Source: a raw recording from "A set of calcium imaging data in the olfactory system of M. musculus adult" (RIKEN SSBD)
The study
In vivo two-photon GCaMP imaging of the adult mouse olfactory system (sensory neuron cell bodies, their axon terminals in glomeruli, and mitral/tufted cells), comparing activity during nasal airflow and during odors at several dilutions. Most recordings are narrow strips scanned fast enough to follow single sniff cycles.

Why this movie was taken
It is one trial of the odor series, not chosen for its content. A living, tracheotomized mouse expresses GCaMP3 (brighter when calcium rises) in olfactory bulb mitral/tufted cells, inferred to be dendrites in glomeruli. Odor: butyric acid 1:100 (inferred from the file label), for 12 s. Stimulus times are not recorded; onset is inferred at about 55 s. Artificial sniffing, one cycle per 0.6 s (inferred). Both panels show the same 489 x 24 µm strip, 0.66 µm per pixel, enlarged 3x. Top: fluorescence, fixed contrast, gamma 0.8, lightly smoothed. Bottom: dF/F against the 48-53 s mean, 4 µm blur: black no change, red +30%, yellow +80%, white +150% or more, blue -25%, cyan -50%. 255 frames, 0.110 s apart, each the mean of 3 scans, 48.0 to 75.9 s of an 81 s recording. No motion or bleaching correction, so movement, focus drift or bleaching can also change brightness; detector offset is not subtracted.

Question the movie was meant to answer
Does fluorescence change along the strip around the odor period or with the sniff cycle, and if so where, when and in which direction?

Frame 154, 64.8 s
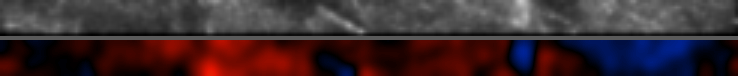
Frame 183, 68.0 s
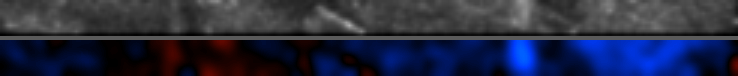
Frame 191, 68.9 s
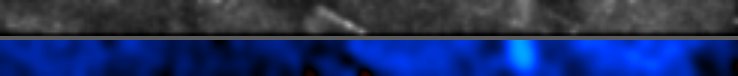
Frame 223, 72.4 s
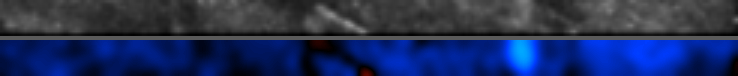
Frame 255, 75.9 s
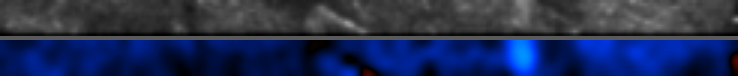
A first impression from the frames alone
Depth of the post-odor low follows pre-odor airflow drive, not odor response size. From the measured values in the notes, the first territory and the oblique-dendrite surroundings pulsed only about 1% before odor and end about 5-10% low. The outer and middle neuropil pulsed about 3-4% and end about 12-18% low. The bright neuropil beyond the possible tufted cell pulsed about 6% and ends about 20-25% low. The first territory had by far the largest odor rise (about 90%) but one of the shallowest lows. After-hyperpolarization or feedback inhibition scaled to each territory's own odor activity would predict the opposite order. Inference: the low may be the removal of a tonic, airflow-driven calcium component that the reference period counted as baseline, so 'below baseline' would mean loss of mechanosensory drive rather than active odor inhibition. Only a few regions were sampled, and brighter regions may also carry less background, which would exaggerate their dF/F.

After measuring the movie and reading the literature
Post-odor dimming loosely tracks pre-odor sniff pulsing
In four repeats of one strip of one mouse's olfactory bulb, places that pulsed more with each sniff before an odor tended to dim more after it, but in only three of the four repeats did this clearly beat the size of the odor response as a predictor, and why the signal dims is untested.

First, what is missing: no movie stops the sniff without odor and none shows sensory axons, so the cause of the post-odor low is untested. The data are four repeats of one strip in one animal.

What is seen. Mitral/tufted neuropil rises with butyric acid, drops at about 67.5 s and stays below its pre-odor level. Tiles that pulsed more with each sniff beforehand sank more in 4 of 4 trials (rho 0.57-0.72; 0.56-0.77 with separate baseline windows). The sign is positive in 16 of 16 territory-trials, and pulse in two trials predicts low in the other two (0.73). One event separates low from odor response: the first territory answered with 118% in this trial against 57-70% in the others, yet its low was 14% against 13-16%.

What goes against it. Pulse beats odor peak in 3 of 4 trials; trial 5 is a tie, and with larger assumed detector offsets it is 2 of 4. A joint fit gives pulse a clearly larger weight than peak in only 1 of 4 trials and a smaller one in trial 5. Without the first territory and the oblique dendrite, trial 5 falls to 0.19. Territory means give 0.66, p=0.16. The bright cell sinks 33-42% with an ordinary pulse, and clipping hides part of its odor response. Within tiles across trials, low barely follows pulse (0.15). So the reader's ordering is broadly right, but not a clean law, and independence from odor response is not established.

What it may mean. Pulses continue after odor at 36-48% of their size, so airflow was not removed. Level and pulse are both reduced in 23 of 24 region-trials. Reduced ongoing drive fits (about 50%, inference); broad inhibition would look alike (25-30%). Unequal labelling or background could give the within-territory relation, though it does not predict the absent pulse-peak correlation (-0.14). Lateral drift is excluded at 0.15 display pixels; slow focus change is not. Averaging three scans should not create the pattern, but smoothing makes tiles dependent and the unsubtracted offset changes its strength.

What is known. The nearest paper opened, PMC13116878, already shows a glomerulus-specific, airflow-dependent baseline; PMC8059884 links mitral/tufted suppression to reduced glutamate; PMC3027679 shows airflow-driven bulb units. The source paper could not be read. Left as new is only the spatial relation between pre-odor pulse and post-odor low, shown in one strip: a modest case of a known kind.

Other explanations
1. Active broad inhibition after odor, about 25-30%: it would also lower level and pulse together, most where ongoing activity is high. Not excluded. Seen against the own-response-scaled version: the one first-territory event and weak peak-low correlation in 3 of 4 trials. For it: trial 5 (0.58), the joint-fit weights, and the bright cell with its clipped, hence underestimated, odor peak.
2. Unequal responsive fraction (label, focus, background), about 15-20% as the main cause and probably a contributor: a tile with more static light has smaller pulse and smaller low. It could produce the 16 of 16 within-territory correlations. Against it as the whole story: odor peak should then track pulse, and it does not across the strip (-0.14). Undisplayed detector offset weakens the between-territory result.
3. Sensory neuron adaptation reducing airflow-evoked input: compatible with the best guess; not testable here.
4. Drift or bleaching, below 5%: lateral shift between pre and post images is at most 0.15 display pixels (about 0.1 µm) in all four movies; the step falls at odor offset. Slow focus change is not excluded: pre-odor brightness rises from trial 2 to 5 (53, 56, 60, 67) while the whole-strip low shrinks from 25% to 19%.

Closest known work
Nearest: PMC13116878 (passages opened). Same: stable, glomerulus-specific basal activity partly driven by airflow, lowered by plugging a nostril, with room for graded decreases. Different: awake, basal ratios; the passages read do not treat a post-odor low or its relation to sniff pulse. What is left as new is only that spatial relation, in one strip.
PMC8059884 (passages opened): suppressive mitral/tufted calcium signals nearly always come with reduced glutamate, favouring loss of excitatory drive; measured up to 0.5 s after offset, not the later low.
PMC3027679 (passages opened): in rats, with deodorized nasal airflow off, most of the air-sensitive cells had no activity, and with it on most were breathing-locked. No post-odor low in the passages read.
PMC4585128 (passages opened): 30 s odor reduces later glomerular responses for minutes; response size, not resting level.
PMC3610170 (passages opened): sniff-triggered responses, also in clean air, and summation over sniffs; no post-odor relation.
PMC4219419: opened, no matching passage. PMC8474650: abstract only, not opened.

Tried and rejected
Shared baseline window as cause: separate windows give 0.56-0.77. Shared noise: cross-trial prediction 0.73. Lateral drift: at most 0.15 display pixels. Clipping: under 0.1% of all pixels, but the bright cell is clipped in odor, which invalidates its peak. Frame averaging over 3 scans and smoothing attenuate a 0.6 s rhythm slightly and alike everywhere (inference); spatial smoothing makes neighbouring tiles dependent, so the tile count overstates n and circular-shift p values (0.012 or less) are optimistic. The excerpt ends at 75.9 s, so full recovery within a trial is not seen. Rejected reading: 'airflow stopped'. Not rejected: broad inhibition. Withdrawn from my first draft: that the low is 'largely independent' of odor response. A check was empty.

